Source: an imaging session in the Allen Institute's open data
# A motor cortex neuron that waited for the spout it was supposed to move

One neuron in the motor cortex of a thirsty mouse was wired to a water spout. The brighter the cell's calcium signal, the faster the spout came. The mouse collected water on 148 of 155 trials, which looks like mastery of a brain–computer interface.

The cells tell a different story. The chosen neuron was no more active during the task than at rest, and it was quietest when the spout was farthest away. The spout crept in anyway, carried mostly by noise in the measurement. As it neared the mouth, the surrounding cortex switched from one set of cells to another, and only then did the chosen neuron tend to fire and hurry the last steps. Halfway through the session even this late firing fell by more than half, while its partners carried on and the water kept coming.

The session therefore shows how upper-layer motor cortex meets an approaching reward, and how loosely a single cell can be tied to the group it fires with. All measurements come from one session in one mouse.

## The circuit and the task

Layer 2/3 of motor cortex combines input from sensory cortex and thalamus with dense local connections, and it drives the deeper layers that command movement. Mice can learn to raise the activity of one chosen cell there, the conditioned neuron. In the published version of this task, experimenters picked an active cell that responded little at the start of a trial. Its activity roughly doubled within 40 trials while most neighbours changed little, and its bursts produced most of the spout's travel in the last second before reward (Daie and colleagues, 2026, preprint).

Here an eight-month-old male sat head-fixed in a tube while a field about 830 µm wide, 150 µm below the surface of primary motor cortex, was imaged 30 times a second for 33 minutes. The mouse carried the Ai230 transgene, which supplies the calcium indicator XCaMP-G. The labelled cells are probably mostly excitatory, but the records do not establish their class or the animal's earlier training.

Each trial began with the spout withdrawing and a tone sounding. The spout then had ten seconds to make 13 steps, after which a lick released water. It stepped whenever the conditioned neuron was brighter than a threshold, and faster the brighter it was. The task was made harder in stages, until a given excess of brightness was worth 2.6 times less than at the start.

Of 1,277 candidate cells, 415 produced enough clear calcium transients to study. I call these transients bursts, since each probably reflects several spikes. The typical active cell gave about two a minute. The conditioned neuron was among the most active 1%, with bursts about a quarter of a second wide. Response sizes below are percentages of a cell's baseline fluorescence.

## The spout came whether or not the neuron burst

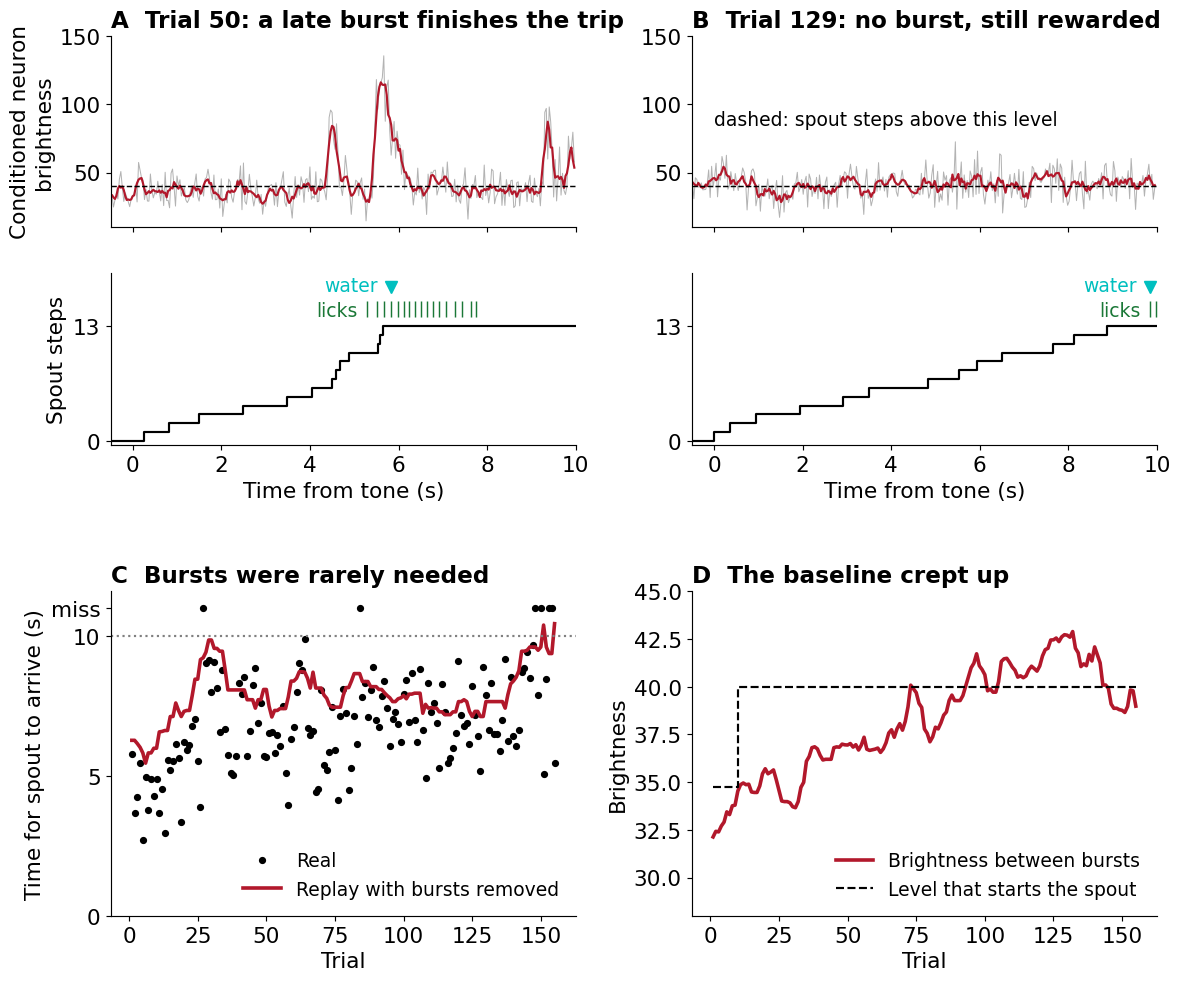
The neuron did have control. The spout took 5.2 steps a second during its bursts and 1.6 a second between them. But 1.6 steps a second covers the whole trip in about eight seconds, inside the time limit. Only 23% of all steps fell within a burst, and on 36 of the 149 completed trips the cell produced no detectable burst at all (panels A and B).

A simple model of the spout, fed the cell's recorded brightness, reproduced the real arrival times with a typical error of 0.35 seconds. With every burst removed, the model spout still arrived on 93% of trials, against 96% in reality (panel C). Bursts saved a median of 0.7 seconds on a trip of 6.7 seconds. In trials 11 to 83, the neuron's best period, they saved about 1.5 seconds, and afterwards only 0.4.

The cause lies in the measurement. The cell's brightness flickered from frame to frame by about a quarter of its baseline. That was enough to cross the threshold again and again, and downward flickers never pushed the spout back. Single spikes too small to resolve may have contributed.

The baseline also climbed by about a quarter, eventually passing the threshold itself (panel D). This was not special to the conditioned neuron: 88% of cells brightened, by a median of 24% across the field, probably because the focus drifted. Without that climb, the model spout arrived on only 56% of trials, even with all the bursts left in. Drift had cancelled much of the added difficulty.

From the mouse's side, then, a tone announced a spout that would nearly always arrive some seconds later. The animal seldom waited for it to stop. On 80% of rewarded trials the tongue touched the spout before it had finished moving, typically at step 11 and never before step 9, when it was presumably still out of reach.

## One population hands over to another before the tongue lands

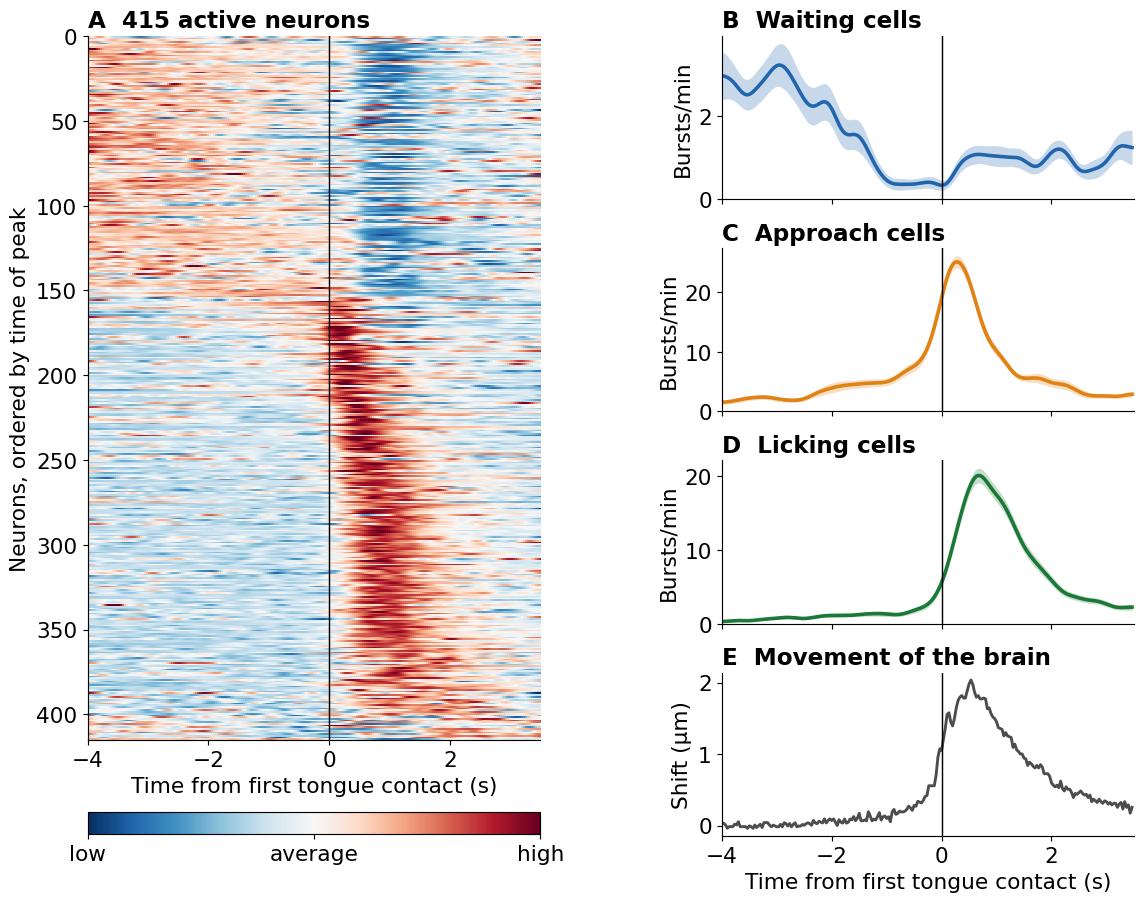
The tone and the withdrawing spout did little to this patch of cortex. Only 2 to 3% of the 415 cells brightened reliably by more than 10% in the following 0.4 seconds. Activity was organised around the first touch of the tongue. In the second after it, 119 cells (29%) increased both their fluorescence and their burst rate.

Responses formed a continuum (panel A), but three groups describe its main features. The curves and rates come from trials that were not used to choose the cells.

Waiting cells, 51 neurons or 12%, were most active while the spout was far off. They gave 4.0 bursts a minute early in the trial, began to fade about three seconds before contact, and fell to 0.4 a minute in the last second (panel B).

Approach cells, 53 neurons or 13%, did the opposite. They began to climb about three seconds before contact, going from 1.2 bursts a minute early in the trial to 8 in the last second and 20 in the first second of licking. The typical cell peaked 0.3 seconds after contact (panel C).

Licking cells, 41 neurons or 10%, stayed nearly silent until the last half second. They then rose to about 18 bursts a minute and peaked 0.9 seconds after contact (panel D).

The first half of this handover barely shows in the population average. The mean cell gave about two bursts a minute both early in the trial and just before contact, while its fluorescence crept up by about 5%. Only with licking did the rate triple, to 5.8. For some seconds, the cortex changed which cells were active far more than how much activity there was. Approach cells were scattered among the others, with no detectable clustering, and their signals were far larger than those of the surrounding mesh of axons and dendrites.

The switch reversed after drinking. Just before the next trial, with the spout still at the mouth, waiting cells were back to 2.7 bursts a minute and approach cells down to 1.3. A nearby spout alone was not enough to sustain the approach pattern.

Ramping activity before a lick is well known in mouse frontal cortex, where it has been linked to the timing of the movement (Yang and colleagues, 2025). In the published task, a pole on the spout also lets the whiskers sense its approach. A plausible mechanism here is that input about the nearing spout, or about the coming lick, excites the approach cells, and local inhibition then silences the waiting cells. That is a guess. The tongue was detected only when it touched, so some of the ramp may accompany whisking, posture changes or licks that fell short. Elapsed time and spout position also rose together too closely to say which of them the population followed.

## The surge belongs to the act, not the water

Because the mouse often licked early, touching and drinking could be separated. On 35 trials the water came at least 0.7 seconds after the first touch. Half a second into those dry licks, approach cells were already 70% above their early-trial level, compared with 62% on trials where water came promptly. Licking cells were up 31%, compared with 40%, and went on climbing to about 50% when the licks stayed dry for over a second.

The four unrewarded trials on which the tongue reached the spout agree. Approach cells rose by 48 to 73%, against 60% on rewarded trials.

Water was therefore unnecessary for either group. Licking cells in fact responded half as much when the mouse first touched a spout that had already stopped, 20% against 44%, although it licked nearly as fast. The likely sources are the command to reach with the tongue and the touch of the spout. Expectation of water remains possible, since the mouse presumably expected it whenever it licked.

## Suppression is real before contact and partly optical during licking

About a third of active cells, 131, dimmed while the mouse drank. They form the blue band in the figure above. It would be easy to read this as widespread inhibition, but licking also shifted the brain sideways by about 2 µm (panel E), and probably moved it in depth as well.

Several things point to a change of focus. Among the candidate cells that rarely burst, about 30% dimmed during licking and a similar share brightened, with much the same time course. Cells that the slow drift had brightened most tended to dim. Among active cells that dimmed mainly during drinking, the dip was 7% in the first ten trials and 16% later, after the focus had drifted, although the mouse licked well from the start. Their bursts fell from 2.3 to 0.8 a minute, but imposing the same dimming artificially on their early-trial activity hid enough bursts to give 1.5. About half of their apparent silencing could be optical.

The same movement probably inflates the red band. Licking cells produced sharp calcium transients of their own, but discounting the shared shift removed up to a third of their bursts during licking. The approach cells' bursts before contact were unaffected.

The waiting cells also stand up well. They fell nearly silent while the brain had moved only about 0.3 µm. Artificial dimming stronger than they showed at that moment reduced their 4.0 bursts a minute to 1.8, well short of the observed 0.4. The best evidence for true suppression in this circuit thus comes before the tongue lands. Calcium signals cannot tell whether the cells were inhibited or simply lost their excitation.

## The conditioned neuron fired when the spout was already close

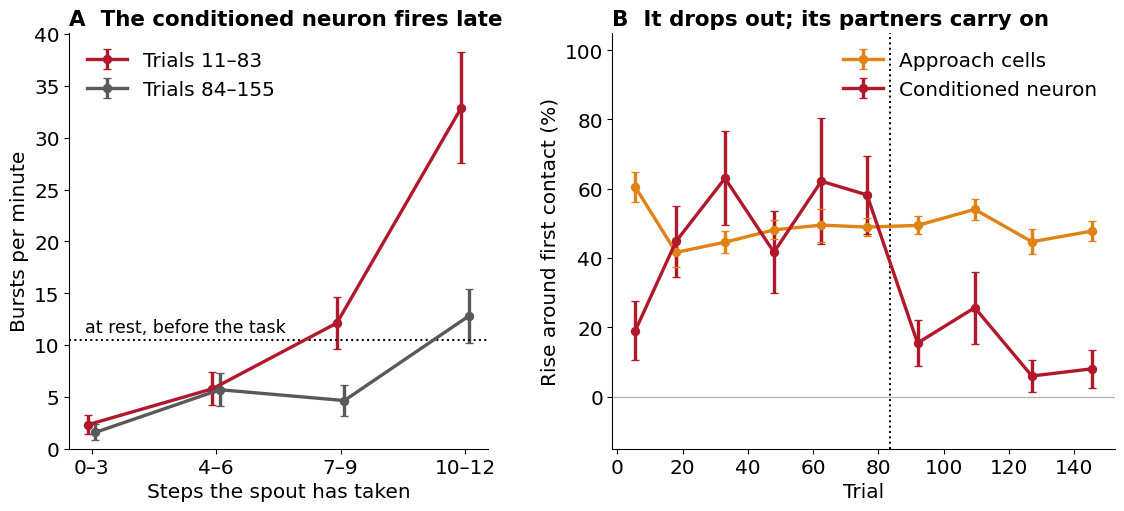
The quickest route to water would have been to fire from the tone onwards. The conditioned neuron did not raise its overall output at all. At rest before the task it gave 10.5 large bursts a minute, counting those at least 60% above baseline. It gave about 11 in the first four minutes of the task, 9 over the first half and 6 over the second. What the task changed was when it fired. During trials 11 to 83 it gave only 2.3 a minute over the spout's first few steps and 33 a minute over the last three (panel A).

Some link between bursts and arrival is built in, because bursts move the spout. That does not explain this pattern. Bursts began five times more often per second in the near half of the trip than in the far half. When the same activity was shifted in time and played through the model spout, the ratio was 1.2, and rarely above 2. The pattern also held for the first burst of each trial alone, whose timing was predicted better by spout position than by time since the tone. Nor was it only a response to the tongue's touch: with the spout near but not yet licked, the rate was already 15 a minute. Three quarters of those bursts came within half a second of contact, when the tongue may already have been reaching.

The cell was behaving like a late-firing approach cell. Its bursts near the end of the trip coincided with a 41% rise in that group. Yet 55 bursts that came early in trials or between them, away from licking, brought no reliable rise in the group. The neuron appears to follow the approach cells or share their input, with no sign that it can recruit them.

This suggests a loop that runs partly through the outside world. Noise brings the spout near, the mouse prepares to lick, the approach population becomes active, and the conditioned neuron fires and pulls the spout through its remaining steps. Such a loop would produce a burst just before reward without the animal ever using the neuron to start a trip.

## The neuron dropped out while its partners carried on

The conditioned neuron's response around first contact was 19% in the first ten trials and 54% in trials 11 to 83 (panel B). Over a third of that peak response is expected simply because bursts bring the spout within reach. The early rise resembles published learning. In the last second before the spout arrived, its gain over the first 40 trials was the fourth largest among the 415 cells. The evidence is modest, however. It rests on ten starting trials, the task was getting harder at the same time, and the rise was not reliable when measured over the whole near half of the trip.

The later fall was much clearer. From about trial 84 the response dropped to 14%, and bursts in the near half of the trip fell from 20 to 8.5 a minute. Shuffling the order of trials virtually never produced so large a break. Over the same two periods the approach cells held steady around contact, at 47% and 49%. Many individual cells did weaken, but among 44 bright cells with strong early responses the typical one kept 85% of its response. The conditioned neuron kept 26%, among the three lowest.

The cell had not faded from view or lost the ability to fire. Between trials it gave about seven bursts a minute before the break and five to six after, and its bursts were only about a tenth smaller. What it lost was most of its extra firing near the spout, although it still burst about three times as often in the near half of the trip as in the far half.

Satiety came too late to be the whole explanation. In trials 84 to 118 the mouse still reached for the moving spout on 88% of rewarded trials, against 90% before. Only afterwards did this fall to 50%. Licks per reward were by then down to 8 from an early peak of 17, and the licking cells had weakened by a third. The approach cells' early ramp shrank too, so declining vigour may well have contributed.

The break coincided with one of the increases in difficulty and with the first miss since trial 27, and it came shortly before the drifting baseline passed the threshold. Bursts were then worth less, and noise was worth more. My guess is that an extra drive to this cell, maintained while it usefully shortened the wait, lapsed when it no longer paid. An unseen change in the mouse's movements would fit equally well. In either case, a neuron can largely leave a stable population pattern within minutes while firing much as before at other times.

## The approach cells already flared together at rest

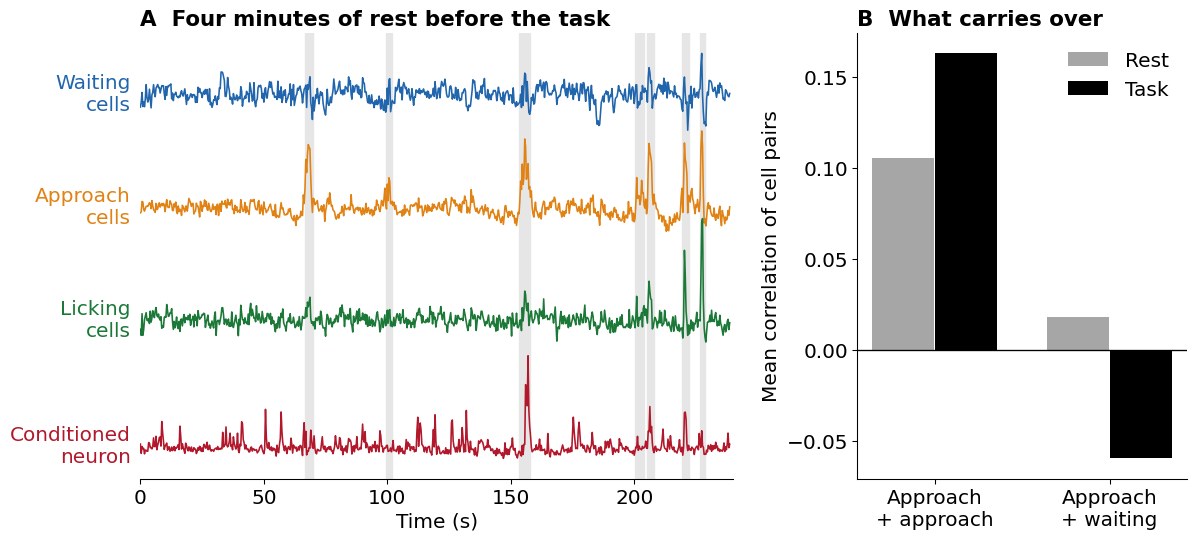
During four minutes of rest before the task, the future approach cells became active together in seven episodes lasting one to three seconds (grey bands). Pairs of them had a mean correlation of 0.11, compared with 0.04 for random sets of cells and 0.16 during the task. Outside those episodes, little of the coupling remained.

The conditioned neuron leaned only slightly towards this group. Its resting activity correlated with their average at 0.35, but also at 0.24 with equally large sets of other cells. It was about twice as strongly correlated with individual approach cells as with the rest. Most of its resting bursts occurred outside the shared episodes, and there its link to the group vanished.

The opposition between approach and waiting cells was not evident at rest. Their pairwise correlation was +0.02, compared with −0.06 in the task. The opposition may depend on the task, but fluctuations shared by the whole field raised resting correlations enough to hide a weak one.

These resting results are the least secure. Cells were imperfectly matched between rest and task, and a shorter, more poorly matched rest after the task showed neither the group's coupling nor the conditioned neuron's link to it. Behaviour was not available at rest, but the episodes disturbed brightness across the field, as spontaneous movements would. If that is what they were, the approach cells are an existing movement-related population that the task calls on once per trial, and the conditioned neuron was at most a loose member of it beforehand.

## What this circuit was doing

This patch of layer 2/3 mainly tracked the passage from waiting to acting. One set of cells was active during the wait, another replaced it over the last three seconds, and a third joined as the tongue worked. The conditioned neuron took part in that sequence for about 70 trials and then mostly withdrew. The success rate revealed little of this. The spout arrived on 72 of 73 trials while the neuron was most engaged and on 67 of the remaining 72, and the typical trip lengthened only from 6.4 to 7.1 seconds.

